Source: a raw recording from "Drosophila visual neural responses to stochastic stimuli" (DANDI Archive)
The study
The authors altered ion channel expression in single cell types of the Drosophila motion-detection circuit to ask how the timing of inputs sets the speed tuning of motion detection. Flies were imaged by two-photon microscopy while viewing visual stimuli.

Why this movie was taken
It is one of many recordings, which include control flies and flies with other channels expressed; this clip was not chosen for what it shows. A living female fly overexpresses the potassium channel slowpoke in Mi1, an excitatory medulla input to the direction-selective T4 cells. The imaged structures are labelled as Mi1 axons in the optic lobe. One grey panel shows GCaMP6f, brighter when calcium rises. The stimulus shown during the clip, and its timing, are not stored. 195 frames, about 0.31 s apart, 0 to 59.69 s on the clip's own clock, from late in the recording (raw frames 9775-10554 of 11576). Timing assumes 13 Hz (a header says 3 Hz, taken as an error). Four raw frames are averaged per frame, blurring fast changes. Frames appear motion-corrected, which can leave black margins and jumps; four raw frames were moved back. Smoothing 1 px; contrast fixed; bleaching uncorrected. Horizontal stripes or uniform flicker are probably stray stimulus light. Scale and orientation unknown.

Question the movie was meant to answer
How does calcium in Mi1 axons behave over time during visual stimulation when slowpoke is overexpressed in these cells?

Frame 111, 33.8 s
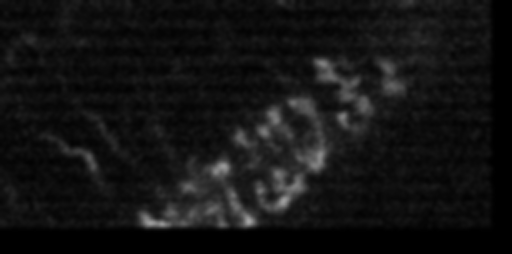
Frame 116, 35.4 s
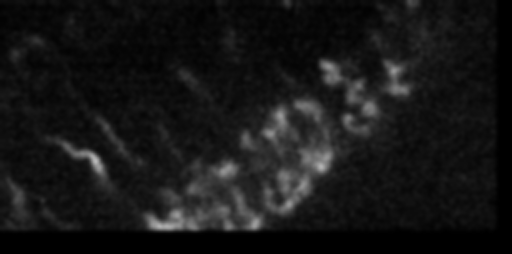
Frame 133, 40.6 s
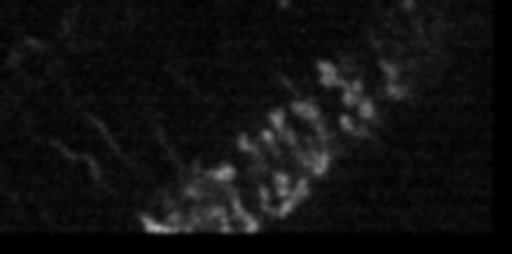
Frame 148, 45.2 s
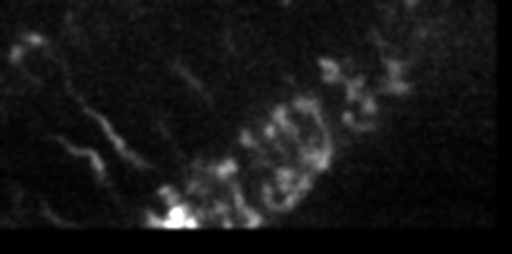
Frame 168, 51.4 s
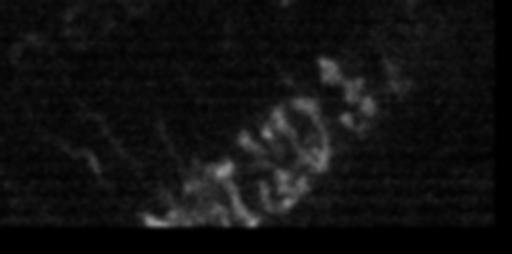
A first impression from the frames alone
Two neighbouring Mi1 processes swap which one responds more from one cycle to the next. Seen: at 35.4-35.7 s the bent shaft is the brightest shaft while the edge terminal, long shaft and loop stay weak. At 45.2-45.8 s the order reverses: terminal, long shaft and loop are very bright and the bent shaft is modest. At 16.9 s and 25.5 s both are strong. The bent shaft also peaks at its own times (15.7, 38.2 and 39.1 s). A shared change in excitation, expression level or bleaching cannot reverse the ranking between cycles. Inference: these are probably two Mi1 neurons in adjacent columns, and the stimulus features, or their direction and phase, differ between cycles. The lag between the two shafts could then act as an internal readout of stimulus motion even though the stimulus file is missing. Depth motion that brings one shaft and then the other into focus is the main alternative.

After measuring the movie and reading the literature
Neighbouring fly visual fibres take turns responding
In one living fly's visual system, two neighbouring nerve fibres mostly brighten together, but in some bouts one responds much more strongly and in others its neighbour does, most simply because they belong to two cells looking at slightly different spots in the scene.

Untested first: no stimulus file, volume stack or calcium-insensitive channel exists for this clip, so cell identity, column adjacency and receptive fields are inferred.

Mi1 cells repeat column by column across the fly medulla (established knowledge), and single Mi1 cells have local receptive fields (PMC13211874). The first reader saw two neighbouring processes swap which one responds more. In this one pair, in one fly, the pixels bear this out. Requiring separate parts of each shaft to agree, 15 of 195 frames favour the bent shaft and 11 the long shaft, with no disagreement; 24 of these 26 lie in the active periods. Two of six periods lean to the bent shaft, two to the long shaft, two are balanced. At 35.4 s the bent shaft rises 2.5 fold over rest and the long shaft 1.2; at 45.2 s the values are 1.1 and 3.1 (frames). Bent-shaft parts correlate at 0.94, while long shaft, loop and edge terminal form another coherent set.

Several measurements limit this. The same test within the long shaft alone gave 0.50 rather than zero, against 0.83 between shafts. Two long-shaft parts correlate only 0.66. Part of the ratio change occurs at rest. The bent lead is firm in single frames but not as a period mean, and the two shafts share much of their signal (r 0.79). The swap is in relative response; the bent shaft is usually brighter in raw units.

Focus motion is unlikely rather than excluded. Focus proxies explain 10% of the ratio, and simulated blur or displacement changes it by at most 1.24 fold, against about 3- to 4-fold in the data. Averaging four raw frames could hide short lags but not create the imbalance; the 60 s excerpt cannot say how common it is.

The simplest account is two Mi1 cells viewing different places under a patterned, changing stimulus (about 70%). The record's title mentions stochastic stimuli, which would fit.

The further idea, that lag reads out stimulus motion, came out against here: zero lag is best in five of six periods. In another slowpoke fly, three of four neighbouring pairs show separate signals, and one pair changes order between bouts. The control fly is only suggestive (two of three pairs, no higher than the one-shaft control), a third slowpoke fly does not show it, and the NaChBac movies could not test it. No slowpoke effect can be claimed.

The nearest opened paper, PMC13211874, already implies position-dependent responses in Mi1; what is left is one example pair. The source paper could not be opened. The observation is sound and the biology ordinary.

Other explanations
1. Two cells differing for a non-spatial reason (spontaneous or state changes, gain, different slowpoke level), about 10%. For: stimulus unknown; ratio varies a little at rest. Against: 24 of 26 imbalanced frames fall in active periods, 2 of 80 frames outside.
2. One process is not Mi1 (off-target label), about 8%. For: the loop is an unusual shape. Against: both are active in the same periods; no direct test possible.
3. One neuron with branch-specific calcium, about 7%. For: shared signal, the bent shaft runs toward the same edge, and long-shaft parts correlate only 0.66. Against: bent variance explained by long or terminal is 0.38 and 0.34, while its own parts agree at 0.94.
4. Depth or focus motion, about 4%. For: no calcium-insensitive marker; one-shaft control of 0.50. Against: simulated blur of 2.5 px or a diagonal 3 px displacement alters the bent/long ratio only 0.92-1.24 fold, whereas the ratio moves about 3- to 4-fold between 35.4 and 45.2 s; shift and focus proxies explain 10% of ratio variance; widths and positions barely change. A true depth change was not simulated.
5. Stray light, bleaching, shared excitation, about 1%: a common factor cannot reverse a ranking.
6. Lag as a readout of stimulus motion: came out against in this clip. Zero lag is best in 5 of 6 periods; the sixth gives 0.30 at zero, 0.35 at one frame and 0.75 at four frames on few points. In rec_15983228 one pair's lag changes sign between bouts, so it is not ruled out there.

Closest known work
PMC13211874 (opened) is nearest: GCaMP6f in single Mi1 axon terminals, with single-cell spatiotemporal receptive fields from noise bars of 5 degrees. Same: cell type, indicator, local receptive fields, which predict different responses in cells viewing different places. Differs: no slowpoke; the passages read give aligned averages, not neighbouring pairs. Left as new: one example of a neighbouring pair swapping rank, in a slowpoke fly.
PMC6823504 (opened): Mi1 voltage and glutamate imaging at about 13 Hz under stochastic stimuli; temporal filters, full-field stimulus in the voltage experiment.
PMC5435463 (opened): EM connectome of T4 inputs in reconstructed columns; anatomy only.
PMC6079023 (opened): Mi1 calcium falls when L1 is activated; no comparison of columns.
PMC7485980 (opened): Mi1 only as a possible serotonin-receptor cell.
PMC3466426 (not opened; abstract): blowfly medulla ensembles.

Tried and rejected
- Lag as motion readout: against in this clip.
- Discrete stimulus classes from amplitude ratio: six periods with ratios 1.19-2.13 are too few.
- Focus and drift: proxies R2 0.10; simulated blur and displacement too small.
- One-shaft controls: 0.17 and 0.50, not zero, so 0.50 is used as the bar for other movies.
- Circular-shift p values are near zero even for one-shaft controls and for dim movies, so they were not used as evidence.
- Exact repetition of the stimulus: cross-period r 0.17-0.39 on average, which cannot separate a changing stimulus from poor alignment.
- RAW DATA HANDLING: averaging four raw frames blurs lags under 0.31 s but cannot make one shaft bright and its neighbour dim on its own. The four moved raw frames do not visibly affect the key frames (dark margins 19-23 rows, median 22). The excerpt is 60 s of about 15 min, so how often swaps occur overall is unknown. Clipping affects the terminal at 45 s and all structures at 17.2 and 25.5 s, but neither shaft at 35 or 45 s. The shafts' 8-bit values were only approximately returned to raw units.

